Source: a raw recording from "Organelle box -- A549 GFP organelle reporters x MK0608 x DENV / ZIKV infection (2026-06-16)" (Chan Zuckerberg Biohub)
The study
Live A549 human lung adenocarcinoma cells carry one GFP organelle marker and one mCherry virus reporter. Wells are uninfected or infected, with DMSO vehicle or MK-0608, an inhibitor of viral genome replication.

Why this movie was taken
It is one of 16 fields of the Zika plus 30 uM MK-0608 well with this marker; companion wells are Zika with DMSO, uninfected with drug, and uninfected with DMSO. Nobody chose it for its content. Top left: GFP-TOMM20, mitochondrial outer membrane (maximum projection, perhaps not the cells' whole depth). Top right: label-free phase, one plane. Bottom left: mCherry pAL17, a ZIKV translocation sensor; from general knowledge, such sensors are anchored in the endoplasmic reticulum and move into the nucleus once cut by viral protease. Bottom right: merge, GFP green, mCherry magenta. Spinning-disk confocal, 0.353 µm per pixel. Four frames, at 0, 6, 12 and 18 h after the first; filming began a few hours after virus was added, dose not given. Gamma 0.7, fixed contrast, bright parts can saturate; bleaching, drift and focus are uncorrected. Cells can move, divide or detach unseen between frames.

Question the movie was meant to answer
Where is the sensor signal in the cells, how do the mitochondria look, and does either change over 18 h in virus-exposed, drug-treated cells?

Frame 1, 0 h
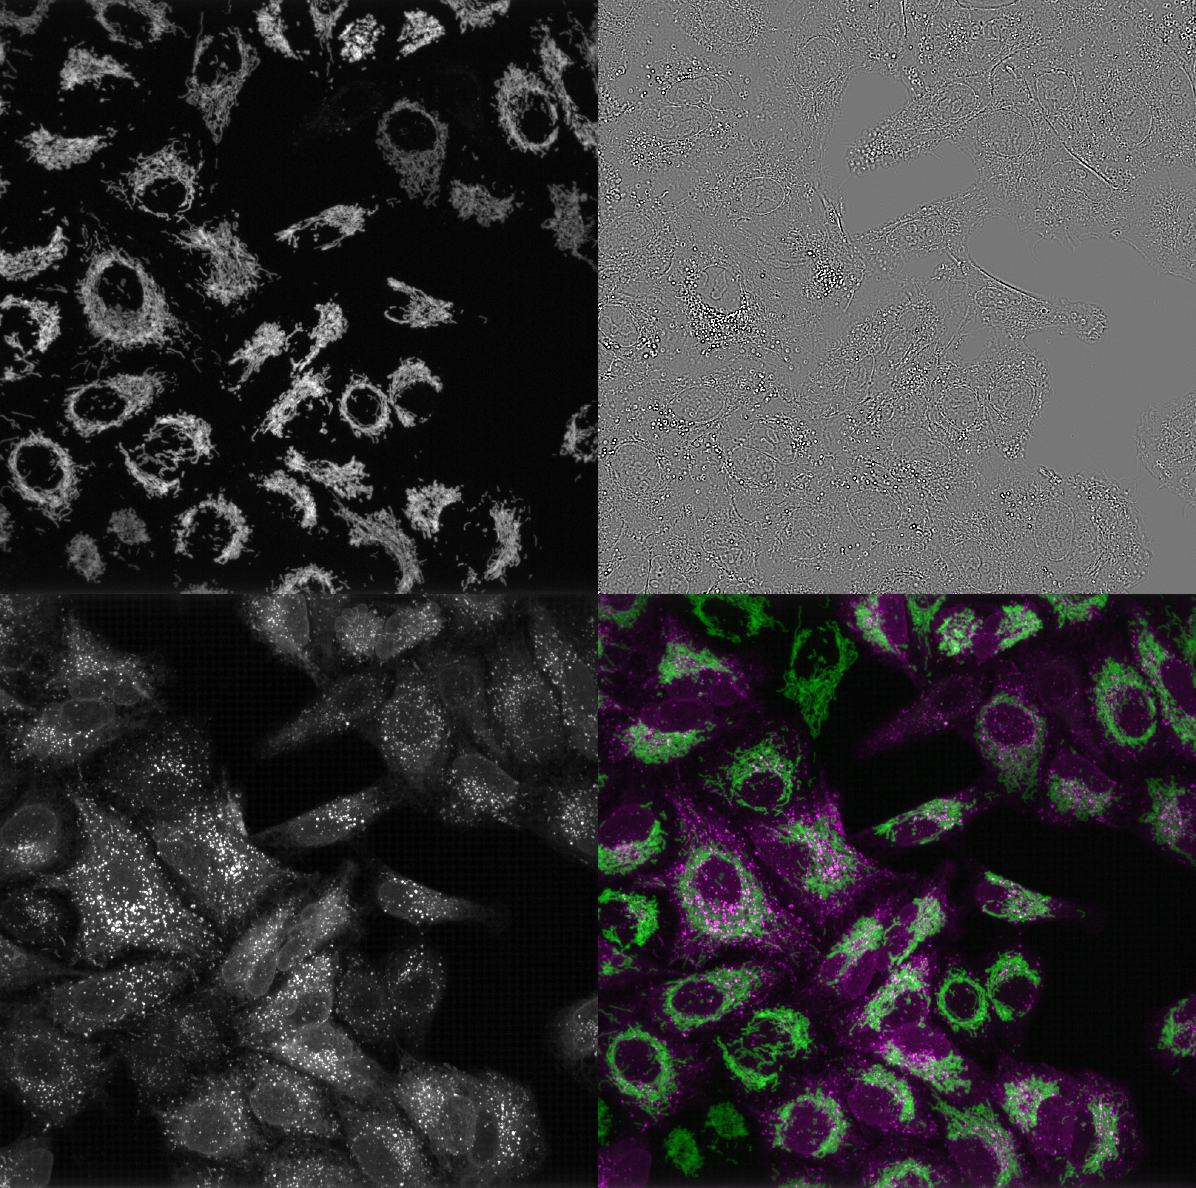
These A549 cells are a host in which Zika, if it enters, translates its RNA genome at the endoplasmic reticulum (ER) and cuts the resulting polyprotein partly with its NS2B-NS3 protease. That protease should also free the ER-anchored sensor, letting mCherry enter the nucleus. MK-0608, a nucleoside analogue, blocks copying of the genome rather than the protease, so the test is whether too little protease accumulates to move the sensor, and whether mitochondria keep their form.

At this start the cells are spread and attached, in a layer with open gaps. TOMM20 outlines mostly tubular mitochondria, ringing nuclei in some cells and gathered into compact, one-sided clusters in others, with loose threads reaching outward. Two cells near the lower left hold dim mitochondria and almost no sensor, so both reporters are probably weakly expressed there.

The sensor is mainly cytoplasmic: a haze that brightens in thin rims around nuclei and turns lacy at some cell edges, as an ER anchor predicts, plus many bright puncta. The puncta may be lysosomes, where mCherry resists degradation, or aggregates; uninfected wells carry them too. Several nuclei show some haze, a few about as bright as their cytoplasm, and a few are already lobed. Uninfected cells look the same, so neither feature identifies infection by itself. Sensor and TOMM20 levels vary independently between cells, so each cell is best compared with itself.

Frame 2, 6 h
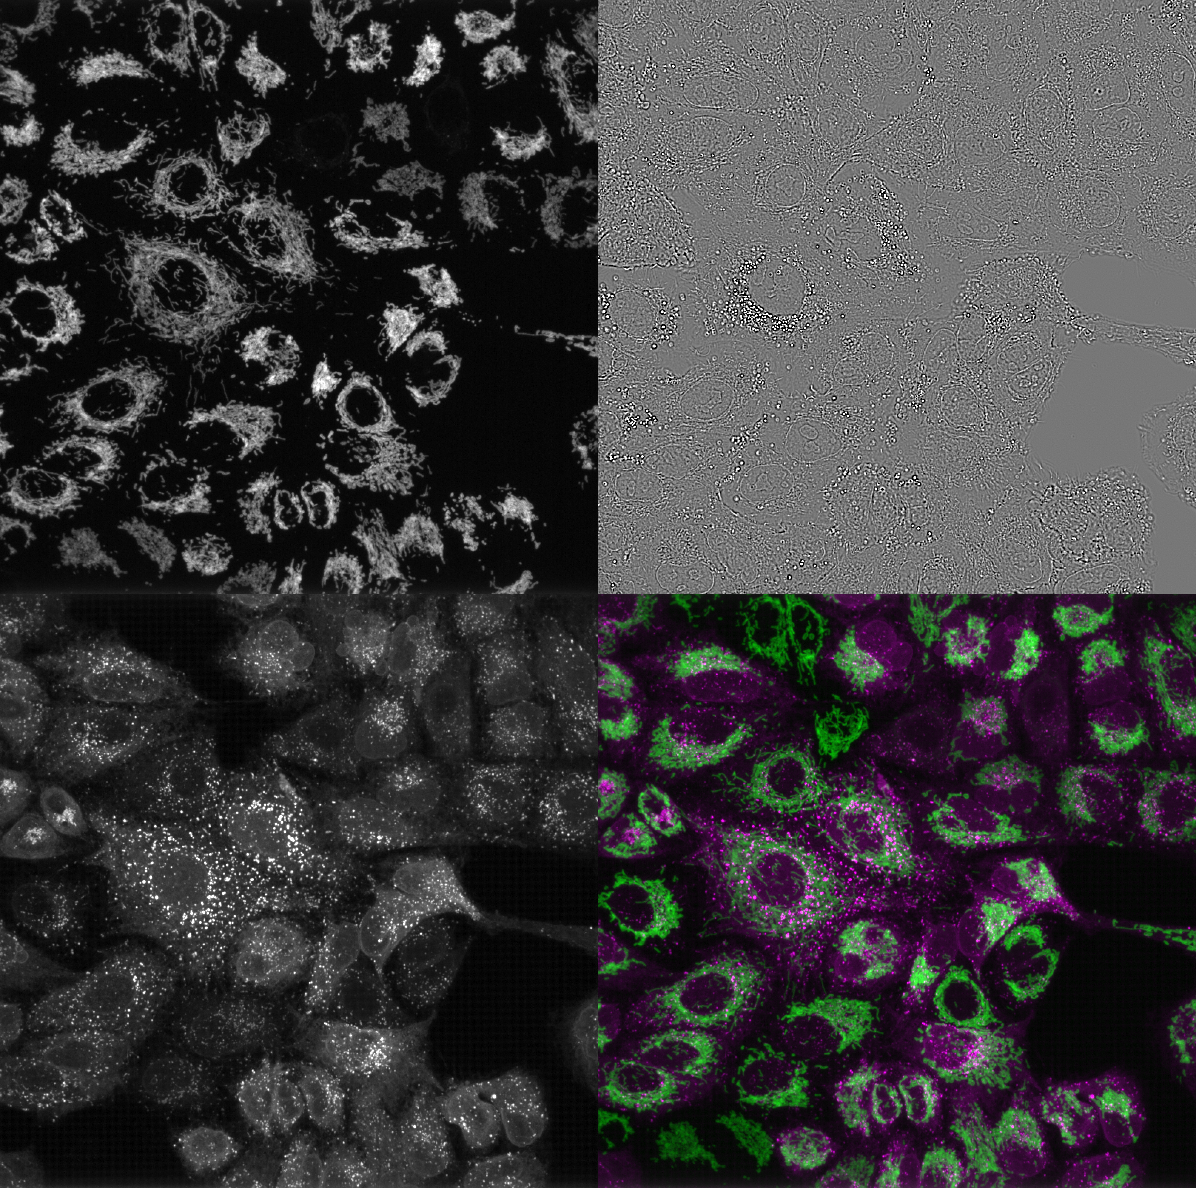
Over these 6 h the A549 cells mostly spread, move and probably multiply, with no field-wide shift of sensor into nuclei. Cells now cover about 92% of the field instead of 84%, and small neighbouring cells sit side by side, including a closely matched pair low in the layer, probably new daughters, though no division was caught. A cell at the remaining gap sends out, or meets, a long process carrying mitochondrial threads.

Mitochondria stay largely tubular. The large, puncta-rich cell has loosened its network into longer, separate threads, as expected if it flattened; one cell at the lower right shows shorter pieces. The two dim lower-left cells, if the same, have spread their networks while staying poor in TOMM20.

Sensor puncta persist, most densely in two cells that also hold phase-visible vesicles. Across the layer the two match only weakly, so thick perinuclear cytoplasm could bring them together and a vesicular location stays a guess. Small cells at the left edge have brighter central sensor, as puncta packed beside the nucleus rather than a filled nucleus. The quiet nuclei do not yet speak for the drug: a Zika field without MK-0608 also shows no general nuclear shift at this time, so protease is probably still too scarce to read in either well.

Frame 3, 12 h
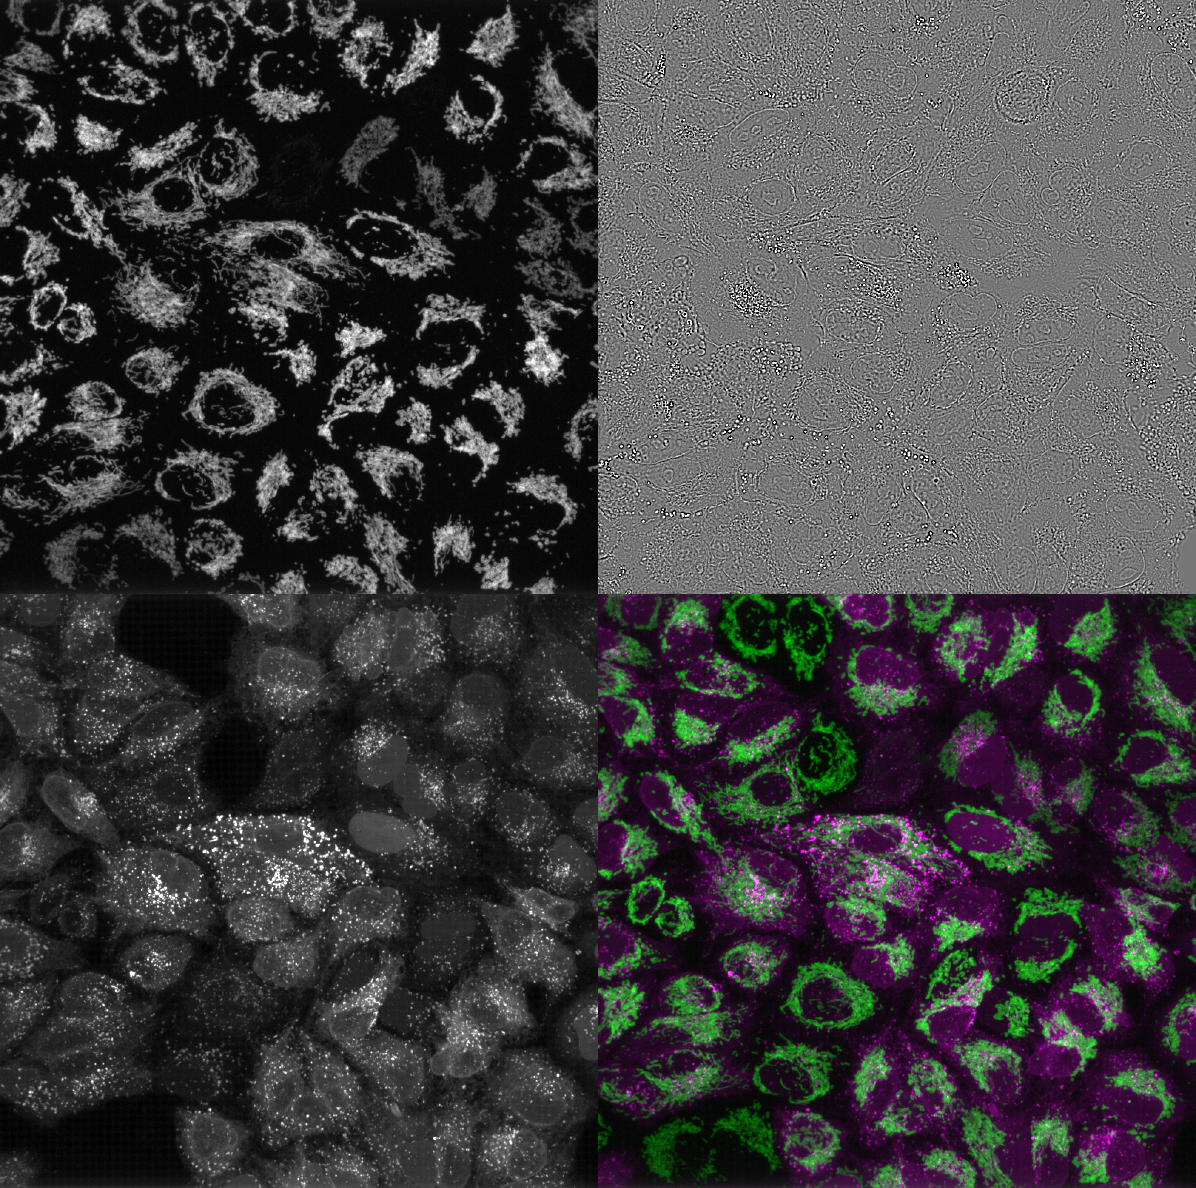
In a minority of A549 cells the nucleus now holds smooth sensor, brighter than its cytoplasm, the first sign in this layer of what protease release should do. The clearest is an oval nucleus ringed by mitochondria beside the puncta-rich cells, nearly three times brighter than its surroundings; a handful of others, in the upper right and at the right edge, are fainter. Uninfected wells lack so clear a case among mature, spread cells at this time, but a few of their nuclei reach the fainter level, so only the oval one is persuasive. A Zika field without drug already has many such nuclei, which fits a delay under MK-0608, though one field per well cannot measure it.

The layer has nearly closed: cells have filled the gap on the right, by spreading, migration and probably division. At the left edge, two small, sensor-poor cells now occupy the place of one sensor-poor cell at 6 h, most likely its daughters. The remaining dark patches in the sensor view are cells with TOMM20 but almost no sensor, so they cannot report protease.

In one puncta-rich cell a dense sensor cluster again sits on phase-visible vesicles, but elsewhere the match is loose. Their formerly open mitochondrial networks are more crowded. Elsewhere mitochondria remain mostly tubular, with shorter pieces in some cells but no general collapse.

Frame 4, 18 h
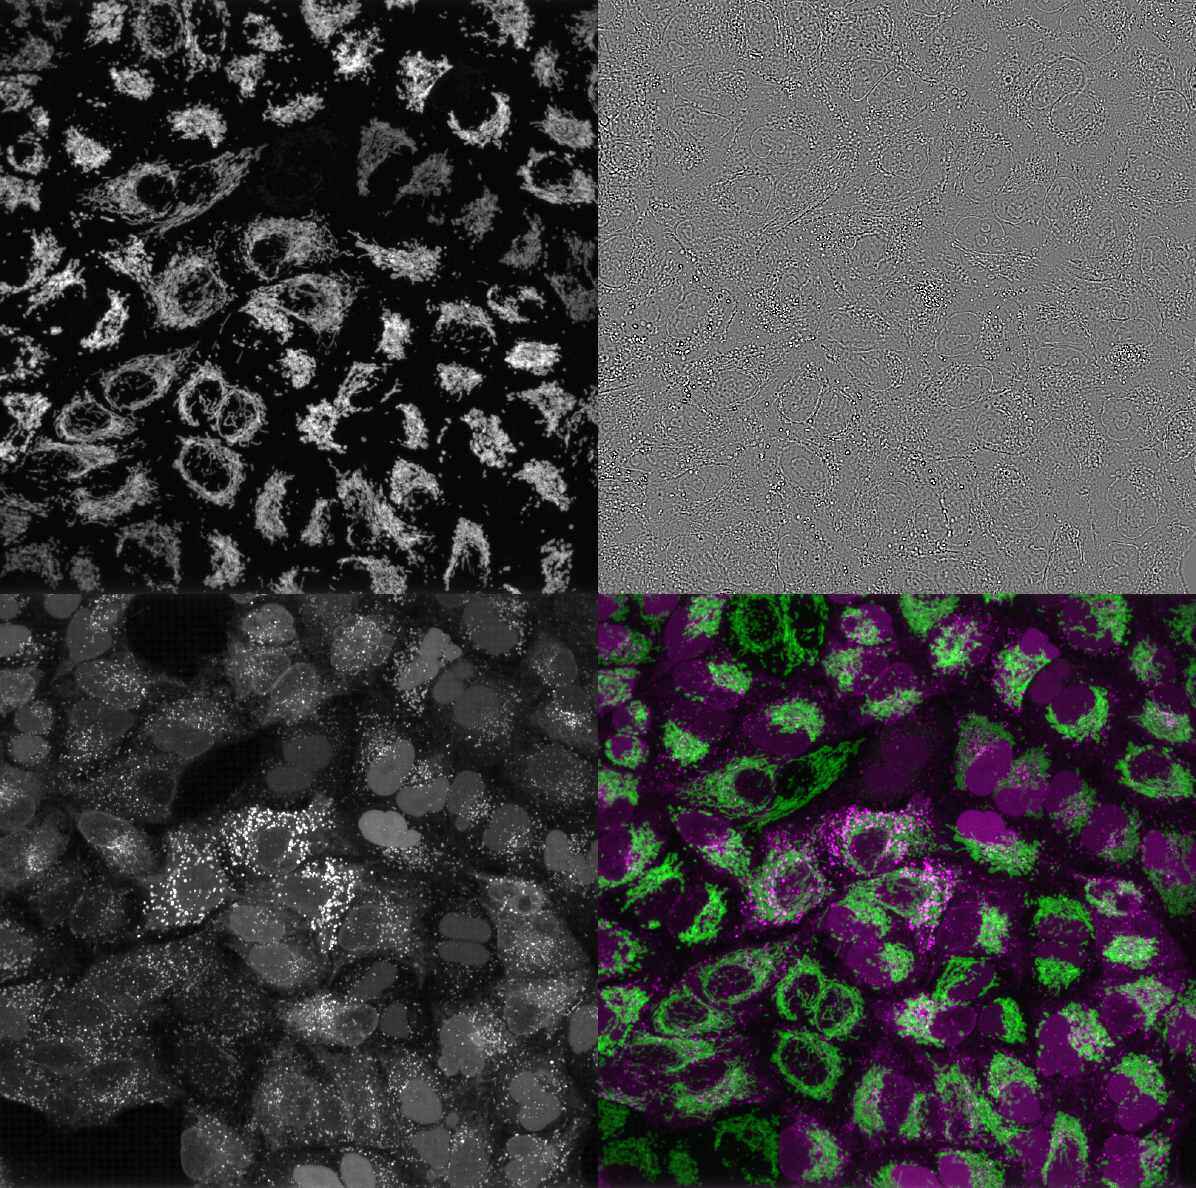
Many more A549 cells now hold the sensor in their nuclei, most simply because viral protease has built up despite MK-0608. At least 15 smooth nuclei stand out, typically about three times brighter than their surroundings, across the upper, right and lower right parts of the layer and at the upper left edge. The oval nucleus flagged at 12 h is probably the same one: its sensor has nearly doubled while its surroundings dimmed, as if a cytoplasmic pool were moving in. It is now notched, and its mitochondria have gathered to one side. Another field of this well changes in the same way, whereas equally crowded uninfected cells, with or without drug, show few or none, so crowding or free mCherry explains little of it. A Zika field without drug shows more and brighter nuclei, so the drug probably delays replication without stopping it; translation of incoming genomes could also add some protease.

Mitochondria differ between cells, but not clearly with the sensor. Many cells with sensor-rich nuclei have compact, one-sided clusters of short pieces, yet so do cells with dim nuclei, cells at the start and uninfected cells, so infection stress is not shown. The puncta-rich cells and those at lower left, whose nuclei stay dim, keep long tubules. There, a close pair replaces one ringed cell, probably its daughters, so division seems to continue.

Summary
A549 cells that take up Zika translate its genome at the ER, and the viral protease made there should free the sensor so that it enters nuclei. MK-0608 should keep protease low by blocking genome copying. At 0 h the sensor was mostly ER-like haze, nuclear rims and puncta, with some faint nuclear signal, and mitochondria were tubular, ringed or clustered. By 6 h the cells had spread and probably multiplied, without a field-wide change in sensor location. By 12 h the layer had nearly closed and one nucleus was clearly sensor-rich, with a handful fainter. By 18 h at least 15 were, in the upper, right and lower right parts and at the upper left edge. Uninfected wells stayed almost free of such nuclei, even when crowded, so protease building up despite the drug is the best reading. Compact mitochondria were common in sensor-rich cells, but also in other cells and in uninfected wells.

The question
The movie answers most of it. Sensor begins in cytoplasm and puncta (0 and 6 h), appears in a few nuclei at 12 h and in many at 18 h. Companion fields support infection as the cause: a second field of this well does the same, and three uninfected fields, two with drug, show few or none. A Zika field without drug has many sensor-rich nuclei by 12 h and more, brighter ones at 18 h, which fits a drug that delays but does not stop replication. In Vero cells this compound lost potency when added later than about 10 h after infection, near the start of viral RNA synthesis (PMC4862633), so dose and timing matter. One field without drug is too little to measure the effect. Mitochondria stay mostly tubular, with more short, compact pieces late, but no change beyond that of uninfected cells is established here; the field without drug looks more fragmented. Six-hour gaps prevent reliable tracking.

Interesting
1. Several sensor-rich nuclei at 18 h are notched, with mitochondria gathered to one side, as in the oval nucleus flagged at 12 h. Zika's ER-derived replication sites are known to press on nuclei, and heavily lobed nuclei are striking in the field without drug. Yet lobed nuclei occur here at 0 h and in uninfected wells, and a filled nucleus simply shows its outline better. Low confidence that infection causes it here. Test: stain NS3 or double-stranded RNA with an ER and a nuclear marker, and compare uninfected cells at equal density.

2. Nuclear sensor is patchy: most of the layer has responding cells while the lower left and the puncta-rich group do not. This could reflect which cells were infected first, related daughter cells, or uneven drug uptake or activation. High confidence in the pattern, low on cause. Test: frequent imaging with lineage tracking, a drug dose series, and viral RNA staining.

3. The puncta-rich cells gain coarser sensor clusters by 12 and 18 h, yet their nuclei are no brighter than their cytoplasm. An uninfected well also develops such cells, so the clusters probably reflect how a cell handles the sensor, perhaps trapping mCherry in lysosomes, rather than infection. Whether this hides cleavage or the cells are uninfected is open. Test: LAMP1 or LysoTracker, blots for sensor fragments, and NS3 staining.

